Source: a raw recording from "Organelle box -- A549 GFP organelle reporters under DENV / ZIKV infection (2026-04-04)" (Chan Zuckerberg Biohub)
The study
Live A549 human lung adenocarcinoma cells, each well carrying one GFP-tagged organelle marker, were imaged in 3D every 6 h on an Andor Dragonfly spinning-disk confocal, either uninfected or infected with Dengue or Zika virus. The collection allows organelle markers and cell morphology to be compared across the three conditions.

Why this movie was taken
It is one uninfected control field (well A4; 8 fields with this marker), to be set against Dengue (A5) and Zika (A6) fields. Left: GFP-tagged PNPLA2, a marker for lipid droplets, as a maximum projection that may miss part of the cells' depth; reduced in size, gamma 0.7, fixed contrast, brightest parts may saturate. Right: label-free phase reconstructed from brightfield, one plane. Five frames, at 0, 6, 12, 18 and 24 h after the first; no virus was added to this well. Scale 0.352 µm per pixel. Cells can move, divide or detach unseen between frames. Bleaching, drift and focus are uncorrected. Virtual-stain nucleus and membrane channels are not shown. Fields of one well may overlap and are not independent replicates; the field was not chosen for its content.

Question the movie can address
Without virus, what happens over 24 h to the cells' number, shape and arrangement, and to the level and distribution of the PNPLA2 signal?

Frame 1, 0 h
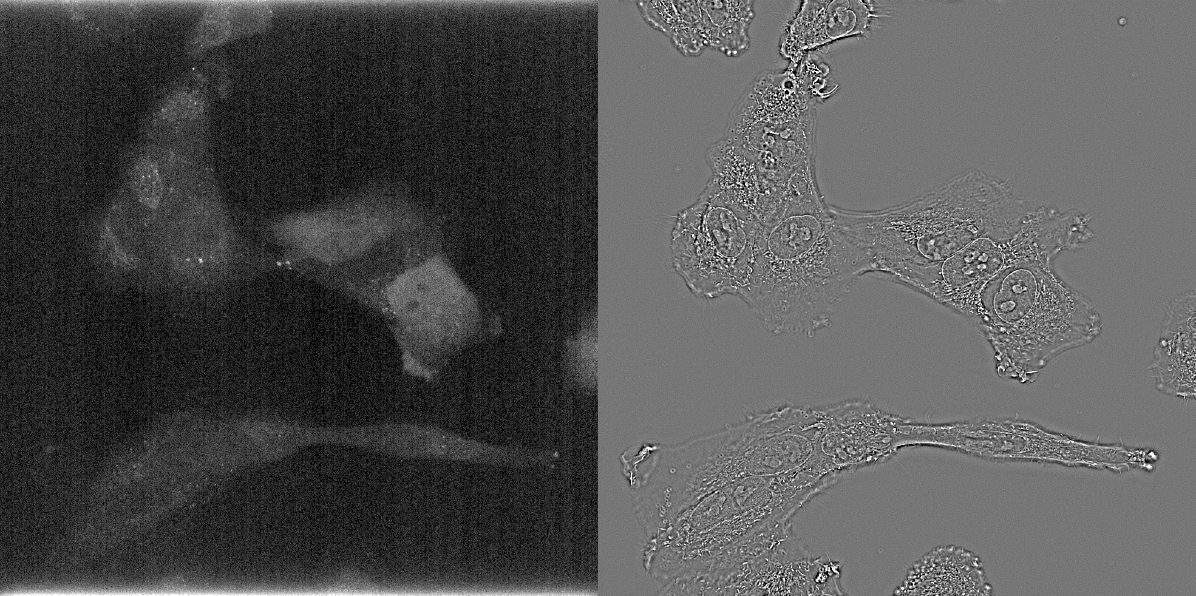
These A549 cells, a line from human alveolar-type lung adenocarcinoma, carry GFP-tagged PNPLA2 (adipose triglyceride lipase, ATGL). In other cells, this enzyme moves between the cytosol and droplet surfaces, where it takes the first fatty acid off stored triglyceride; ABHD5 activates it and G0S2 restrains it. The released fatty acids feed membranes, signalling and mitochondrial oxidation. Dengue and Zika are known to exploit lipid droplets, so this uninfected well shows how much growth, movement and marker change happens without virus.

The culture is sparse, with small islands of flat, well-spread cells covering little more than a third of the substrate. Phase shows intact nuclei with prominent nucleoli, granular cytoplasm around them, thin lamellae at free edges and a few crumpled ruffles. Narrow contacts link two upper islands, and one lower cell stretches into a long spindle, consistent with motile, loosely adherent epithelial cells. No cell is clearly in mitosis.

PNPLA2 is mostly diffuse and weak, and varies strongly between neighbours. In the brightest cell the signal also overlies the nucleus, leaving two dark spots that match its nucleoli, so some GFP is probably nucleoplasmic. The weaker upper cells differ: their signal gathers into patches and arcs beside nuclei, where the cytoplasm is granular, so an organelle-rich zone holds more of the label or adds autofluorescence. Sparse puncta, including some at cell margins, could be droplet-bound lipase, but without a lipid dye they could also be other vesicles or aggregates. Few droplets are therefore visibly decorated at the start.

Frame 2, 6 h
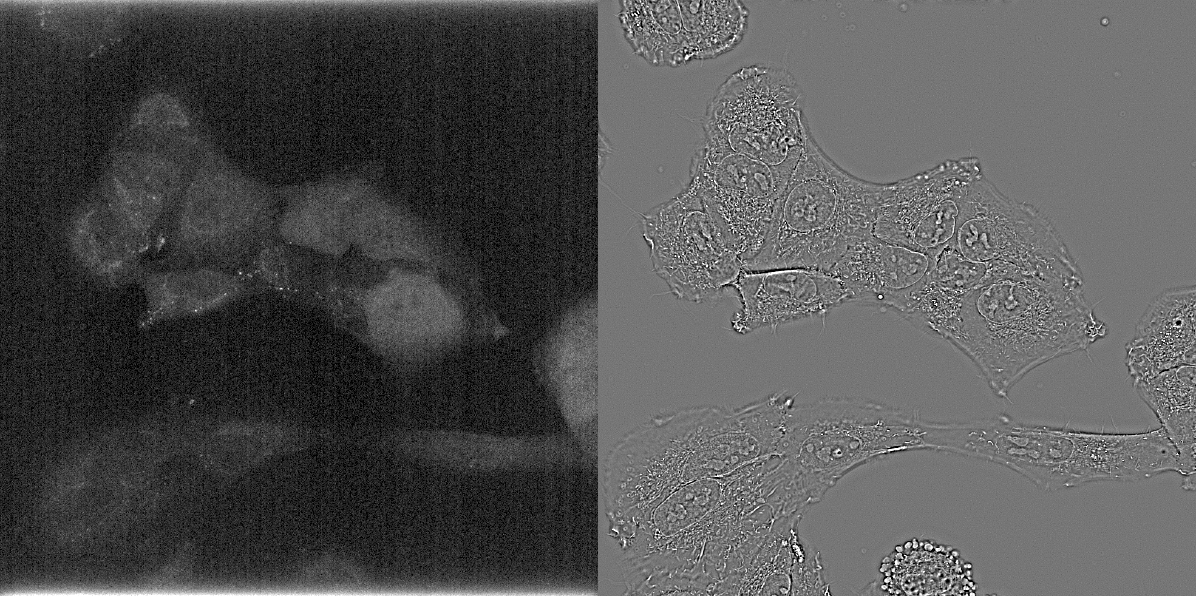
The contact between the two upper islands is broadening into one epithelial sheet: the bridge has widened from about 25 to 44 µm and is now lined with cells. Cell crawling and adhesion probably drive this, helped by proliferation. At its other end the same group has lost the thin tether to the cell above, and its tip is now a rounded free edge, so contacts break as well as form. The joined group shows about ten nuclei where roughly seven were clear before. Two neighbouring nuclei now share the moderate PNPLA2 signal that earlier filled one cell, so they may be daughters, but no mitosis was caught and cells may also have migrated in.

Below, the spindle cell has widened around its nucleus and touches cells that have moved further in at the field's side. The lower isolated cell, already finely beaded at its margin, is now drawn up inside a ring of coarse blebs, which could be mitotic rounding, loss of adhesion or early death.

PNPLA2 stays mainly diffuse in the brighter cells, and the brightest cell of the island keeps its dark nucleoli; a cell entering at the side is at least as bright. The weaker upper cells keep their perinuclear patches and arcs. Puncta line the free edge of the junction region, but there is no broad shift onto droplet-like structures. A stable, mostly soluble pool is the simplest reading, with lipase activity unmeasured.

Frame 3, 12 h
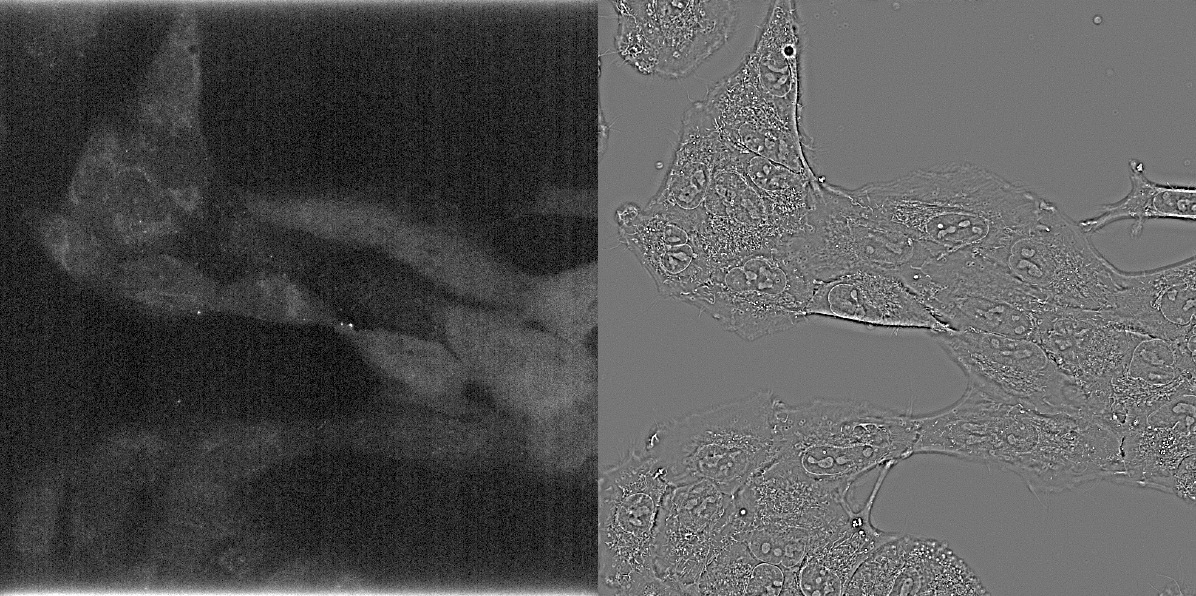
The separate islands are now knitting into one branched epithelial network. The upper sheet has merged with cells from the side of the field, and the former spindle cell has broadened into a bridge to the lower group. Migration, spreading and cell-cell adhesion probably drive this. The upper group gains several nuclei, but incoming cells and unseen divisions cannot be separated. A thin strand beside the lower group is probably a retraction fibre or stretched contact. The blebbing cell is no longer present as an isolated dome; a flatter, granular cell at its former site still carries small beads along its margin and is probably the same cell respread, which would argue against early death.

The island's brightest PNPLA2 cell can no longer be picked out. Moderately labelled cells, about half as bright, occupy its former area, while a cluster as bright as it was now fills the side of the field. It may have moved into that cluster or divided, or spread into a thinner layer; the cluster also includes cells arriving from the side, so the field has not lost its bright cells. PNPLA2 remains diffuse in these cells, and in the weaker upper group it still forms arcs beside nuclei. The row of puncta has reduced to a few bright ones at a narrow junction. A vacuole-like body in the elongated upper cell excludes GFP without a visible rim, giving no sign of lipase recruitment there.

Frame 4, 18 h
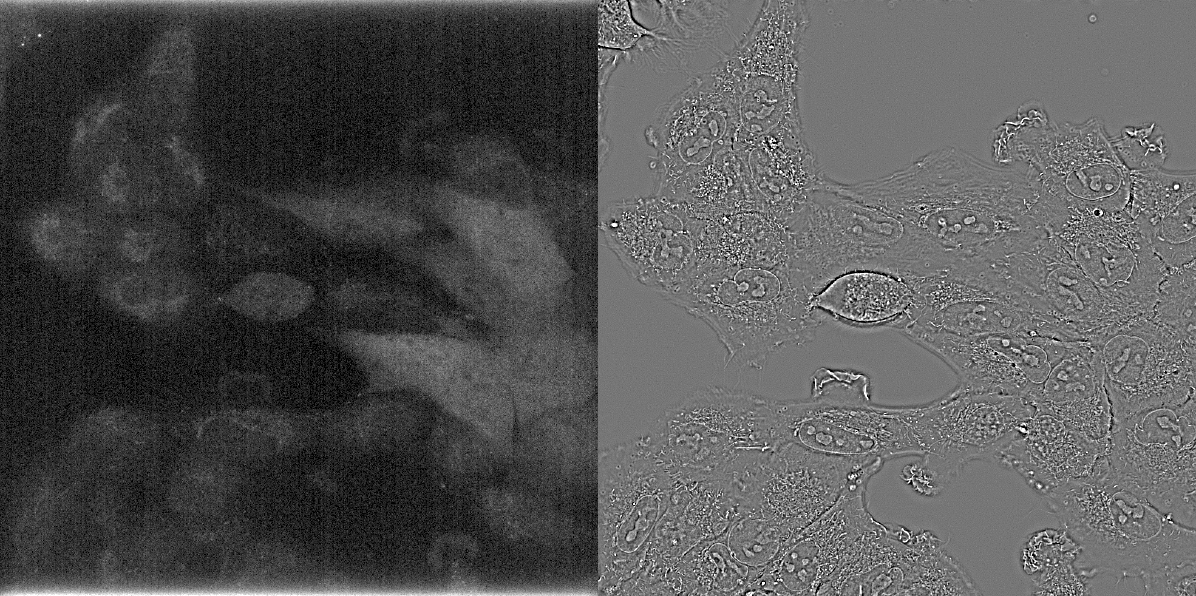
The epithelial network is filling in: cells now pack the side sheet, the bay between the upper and lower groups has narrowed, and the formerly separate cell with protrusions appears absorbed into the sheet. Cells now cover about 70% of the substrate, up from nearly 60%. Migration, spreading and unseen divisions could all contribute.

One margin cell, tapered along the free edge at 12 h, has contracted into a thick lens with pointed ends and an indistinct nucleus. It could be entering mitosis or losing adhesion; no chromosome plate is visible. Its average PNPLA2 is unchanged, but the bright perinuclear patch it had has evened out, as expected if rounding mixes or stacks its cytoplasm. Crumpled folds stand at several free edges, most of them continuous with a thin lamella, and several carry faint GFP. They are most likely ruffling lamellipodia whose folds thicken the cytoplasm, a sign of active edges probing bare substrate and not of dying cells.

PNPLA2 remains diffuse in the brighter side cells, with abrupt differences between neighbours. In the weaker upper group the patches and arcs beside nuclei stand out more sharply, over granular cytoplasm. Their brightness has hardly changed while the signal between them has weakened, so the contrast need not mean lipase moving into patches: thinner surrounding cytoplasm would do the same. Autofluorescence could contribute, and no droplet rims resolve. The bright puncta at the narrow junction are no longer visible, so they marked no demonstrably lasting structure there, although focus could hide them.

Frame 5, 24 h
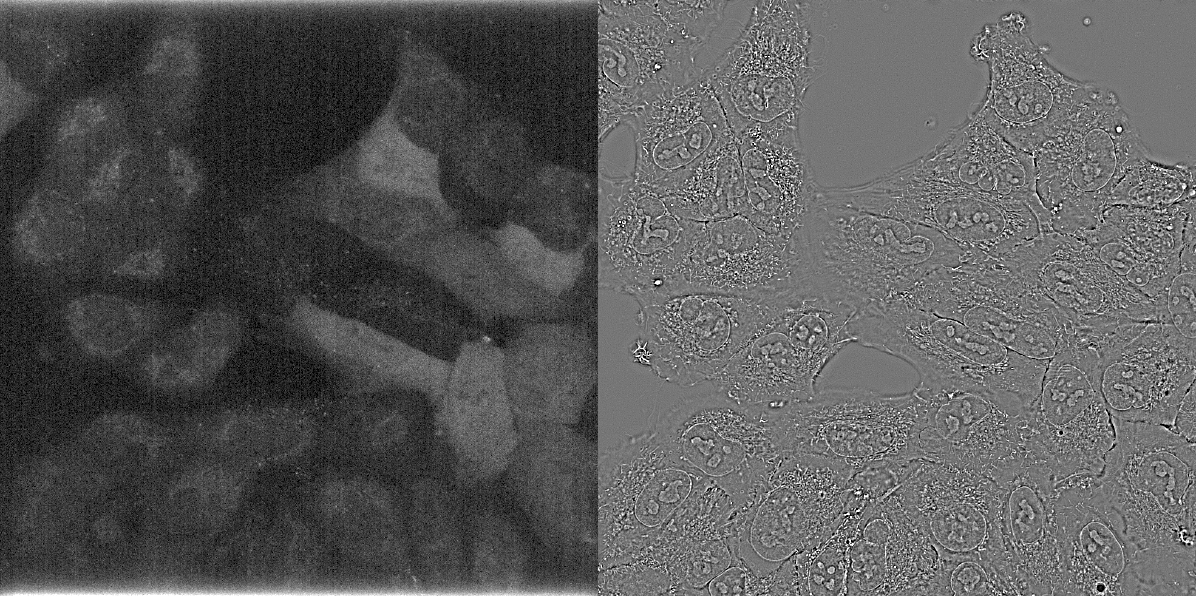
The epithelial network is approaching a continuous sheet, covering about 85% of the substrate: the lower bay has closed, and new contact across the gap between the upper and lower groups has pinched it into a hole about 40 µm wide and an open notch at the side. The upper opening remains. About forty nuclei are now visible, which probably reflects proliferation plus inward migration. Cells along the upper opening share a smooth, concave edge, suggesting tension carried between adhesion points.

The lens-shaped cell is gone. Close by, two adjacent nuclei lie in spread cytoplasm, consistent with division and respreading, though simple flattening or rearrangement remains possible. Most of the ruffled folds have disappeared without widespread cell loss, as expected where their edges have met neighbours; ruffles persist at the tip facing the upper opening.

PNPLA2 still differs sharply between neighbours, now as a mosaic with crisp borders. Two compact, strongly labelled cells stand out in the upper side sheet, but they are no brighter than the brightest cells before, and their label is still diffuse. Perinuclear patches persist in the weaker upper group, supporting a stable distribution there, but no droplet rims resolve. Over 24 h, uninfected cells thus changed mainly in number and in the area they cover. The area per visible nucleus fell only modestly, from about 1,100 to 900 µm², and the PNPLA2 signal averaged over covered area stayed within roughly 12% of its start, without field-wide relocalisation.

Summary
PNPLA2 (ATGL) starts triglyceride breakdown when it reaches lipid-droplet surfaces, so its location hints at how cells handle stored fat. The A549 cells carrying it began as sparse, flat islands (0 h). By 6 h the contact between two upper islands had broadened, a tether to a cell above had been lost, and an isolated lower cell had drawn up and blebbed. By 12 h the islands formed a branched network, and a spread granular cell lay where the blebbing one had been. At 18 h the network was denser, one margin cell had become a thick lens, and ruffled folds stood at free edges. By 24 h cells covered about 85% of the substrate, up from little more than a third, with concave free edges, a small hole and some open bays. Crawling, adhesion and probably proliferation drove this, although no division was caught in this field. PNPLA2 stayed weak and very uneven between neighbours: diffuse in bright cells, patchy beside nuclei in the weaker upper cells from the first frame on. Lipase activity was not measured.

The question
Partly answered. Cell number and arrangement are clear: about fifteen visible nuclei at 0 h become about forty at 24 h, and loose islands become a nearly continuous sheet. Cover rose almost in step with number, so area per nucleus fell only modestly. Division cannot be separated from immigration here, though another field of the same well caught a cell separating its chromosomes at 18 h, so these cells do divide. PNPLA2 shows no field-wide move onto resolved droplets in any frame. Perinuclear patches are present throughout; they look sharper at 18 and 24 h mainly because the signal around them is weaker. Averaged over covered area, the signal stays within roughly 12% of its start, and the brightest cells stay about equally bright. More bright cells occupy one side later, partly through entry from outside the field. Thickness, bleaching and focus prevent a firm statement about protein level per cell. One field cannot establish the uninfected baseline.

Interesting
1. PNPLA2 looks diffuse in bright cells but patchy beside nuclei in weak ones (0 to 24 h). Droplets or another organelle may hold a larger share of a small pool, or autofluorescence may show through. The difference is clear; its cause is uncertain. Test with a lipid dye, untagged cells and ABHD5 knockdown.

2. The brightest cell's signal overlies its nucleus but spares nucleoli (0 and 6 h). Some GFP is probably nucleoplasmic, either intact fusion or a cleaved fragment; in HeLa cells, GFP fusions of the related PNPLA5 lacking their droplet-targeting third lay in cytoplasm or nucleus [PMC3669214]. Confidence is moderate because projection mixes depths. Test with single optical sections, a nuclear dye, and fractionation with blots for GFP and PNPLA2.

3. A lens-shaped margin cell (18 h) is followed nearby by two adjacent nuclei (24 h). A549 cells may divide while still tethered at their ends, but contraction and respreading, or a neighbour moving in, fits too. Confidence is low, since no chromosome plate shows in the lens. Test with a histone reporter imaged every few minutes.

